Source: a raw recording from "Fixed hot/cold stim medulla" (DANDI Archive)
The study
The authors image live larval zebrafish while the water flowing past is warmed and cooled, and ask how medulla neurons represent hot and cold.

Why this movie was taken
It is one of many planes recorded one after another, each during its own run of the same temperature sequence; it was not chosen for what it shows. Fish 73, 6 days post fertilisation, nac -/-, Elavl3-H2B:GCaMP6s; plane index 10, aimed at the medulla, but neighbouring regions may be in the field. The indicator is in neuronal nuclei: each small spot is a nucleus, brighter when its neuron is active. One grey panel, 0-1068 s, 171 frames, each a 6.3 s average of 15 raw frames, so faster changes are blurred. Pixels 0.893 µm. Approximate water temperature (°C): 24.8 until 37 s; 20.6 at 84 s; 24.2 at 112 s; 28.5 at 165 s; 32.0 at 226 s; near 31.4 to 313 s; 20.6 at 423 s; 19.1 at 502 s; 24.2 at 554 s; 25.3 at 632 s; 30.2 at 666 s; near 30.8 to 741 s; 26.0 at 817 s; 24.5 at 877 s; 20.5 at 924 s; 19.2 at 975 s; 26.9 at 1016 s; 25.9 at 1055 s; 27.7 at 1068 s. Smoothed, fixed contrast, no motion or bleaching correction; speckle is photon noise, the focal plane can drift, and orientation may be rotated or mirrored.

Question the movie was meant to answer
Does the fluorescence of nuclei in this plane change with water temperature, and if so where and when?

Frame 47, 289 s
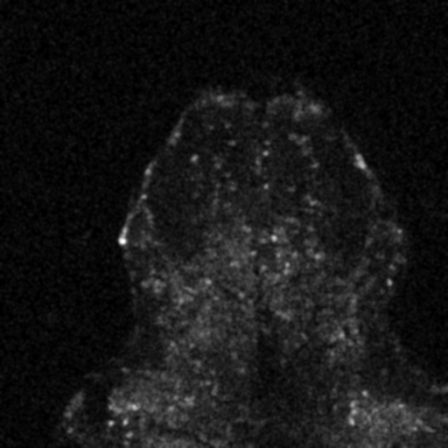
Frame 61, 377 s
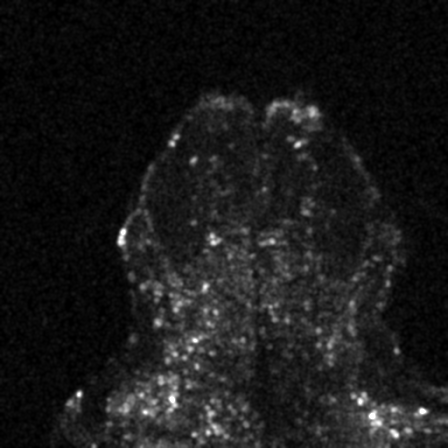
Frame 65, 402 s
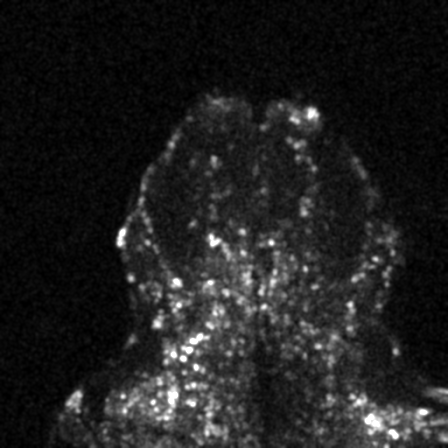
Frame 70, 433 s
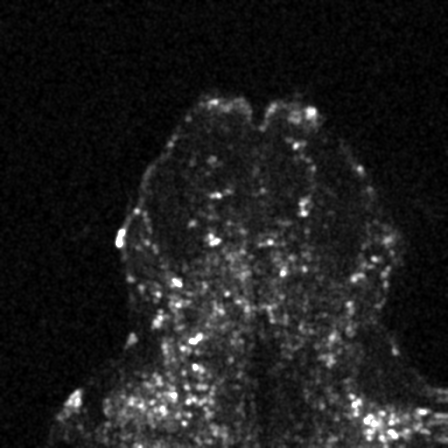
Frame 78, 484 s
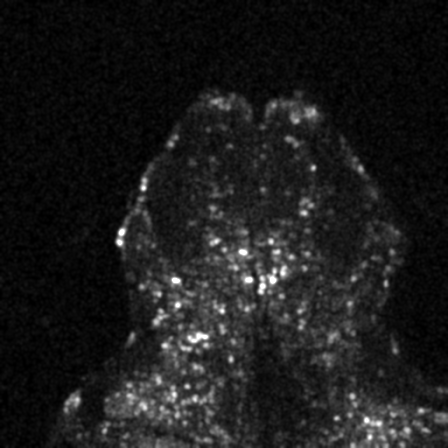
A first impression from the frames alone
Two touching nuclei fire transiently on each warming, next to a slower, longer-lasting warm neighbour. Seen: the pair is bright at 214 s and is the brightest neuronal spot in the plane at 666 s. It is faint or absent at 239, 289 and 697 s although the water is still hot, and the site brightens weakly again around 1030-1037 s. The notes record that the adjacent nucleus peaks later and fades more slowly in all three warmings. Inference: a signal for rising heat and a more sustained, adapting heat signal sit in touching cells. The response seems to need water above about 27 °C, because the site stays quiet when rewarming only reaches about 24 °C (119, 547 s). A rate signal with a warm threshold would explain both. Drift is less likely because the pair switches off on the hot plateau and repeats at the same place.

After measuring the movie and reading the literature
Two neurons signal warming only when already warm
In a larval zebrafish hindbrain recording, two neighbouring spots, probably two cells, lit up together each time already-warm water was getting warmer and went dark once the heat held steady, while a cell about 15 micrometres away stayed active far longer.

What could not be tested comes first: swimming was not available, each plane was run once, and ramps from different baselines also differ in recent history.

Two neighbouring nuclei in fish 73 respond when warm water is getting warmer. They rise strongly on 3 of 3 ramps ending at 28.7 °C or above, drop on the short plateau between the first two, and go dark within seconds of the hot plateau. They respond weakly when a ramp ends at 27 °C and almost not at all on 2 of 2 ramps ending at 24 °C. A small event at 565-577 s, with the water at 24-25 °C, goes against complete silence. The slower warm cell is real but lies about 15 µm away with another nucleus between, and it begins before the pair in the first warming.

The reader's idea, a rising-heat signal with a warm threshold, fits this pair. Two ramps of nearly equal rate give opposite results: from 28.8 °C a strong response, from 20.6 °C at most 4% of it. Warming rate counted only above 26.5 °C predicts 85% of held-out variance; rate alone predicts 2% and temperature alone 21%. A threshold followed by quick adaptation fits as well, so the mechanism is open. The neighbour fits a lower threshold and slower adaptation.

Each frame is a single optical plane averaged over 6.3 s, without projection. Averaging could blur fast onsets and hide bursts, but could not create a response tied to the same ramps. Contrast scaling was undone for gamma, and motion was corrected. One dip at 226 s may be motion. Dropping jittery frames leaves the fit unchanged (R2 0.85). Close spacing may mix light between the two spots.

How general is it? Selecting transient warm sites by stimulus epochs instead of by the pair's shape gave 55 in six movies. A gate improved held-out fits by more than 0.1 in 28, but in only 12 of 38 in fish 72, where the best gate mostly lay near the 22 °C edge of the search. Only 5 of 55, including this pair, pass a strict test; the others are in z12 and fish 72. Thus warm-limited cells recur in 2 of 5 other movies strictly, 4 of 5 loosely, and are a minority.

The nearest paper I opened, PMC10310322, already reports hindbrain cells computing short-timescale heating rate. What remains is the warm-range limit at matched rate. The source paper was not found. This is a well-supported pair and a modest new case of a known kind.

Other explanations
1. Thermal focus drift (about 3%): shifts follow temperature slowly (up to about 2 px), r about 0.4 with the pair; nuisance terms explain 35%. The pair shuts off at 239 s with shifts unchanged. The adjacent-plane depth index is weak (image match 0.16-0.19; r -0.48), so the first reader's depth test has low power.
2. Swimming or motor cells (about 8%): jitter r 0.30; removing high-jitter frames changes nothing. Tail movement not available. Similar cells in z12 show extra events at about 346 and 790 s, unexplained by warming.
3. Recent cooling or adaptation state instead of a temperature gate (about 15%): unthresholded adaptation predicts only 36% held out, but longer or nonlinear history was not modelled.
4. Plain warmth level or plain rate: rejected by held-out fits for this pair, though ungated or low-threshold rate describes most transient sites in fish 72.
5. One nucleus or optical mixing seen as two spots (about 15%): would change the count, not the response.
6. Flow or pump transients: not testable here.

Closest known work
Nearest, opened: PMC10310322 (MINE, eLife 2023), larval zebrafish, nuclear GCaMP6s, laser heat. Same: a receptive-field cluster computing rate of heating over short timescales, almost exclusively in hindbrain; other, slower clusters; nonlinear thermal neurons; cites Haesemeyer 2018 for rate-of-change neurons. Left as new: the explicit warm-range limit near 26.5 °C, shown with rate-matched ramps, in the passages I read.
PMC12151342 (opened at keyword passages): swim generation depends on the temperature derivative; no matching cells.
PMC10624821 (opened at keyword passages): Drosophila ON neurons track rate, both directions, independent of absolute temperature.
PMC10611468 (opened at keyword passages): review; transient versus sustained cool responses in thalamus.
Haesemeyer 2018 and 2019: known only through citation, not opened.

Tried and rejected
- Warm gate as a general property of transient warm cells: rejected. Fish 72 mostly prefers little or no gate; only 5 of 55 sites pass the strict test.
- z8 and z13 as strict repeats: their held-out gated fits reach only 0.39 and 0.33, although better than ungated.
- The agreement of gates in a check is partly circular, since those cells were chosen with the pair's template.
- A check stimulus-only counts: only 18 of 55 transient sites were silent to low warming and cooling (z10 2/3, z8 4/4, z12 2/6, z13 0/2, fish 72 10/38, fish 94 0/2).
- Template search with shift nulls: mostly 0-3 matches, but one shift gave 9-42, probably cooling responses.
- Depth match to planes 8 and 12: too poor to decide.
- Tracking the pair between planes: offsets of 14-20 px leave the nearest similar sites roughly 12-20 µm away; identity not claimed.
- 'Fast and slow cells touch': wrong at this site.

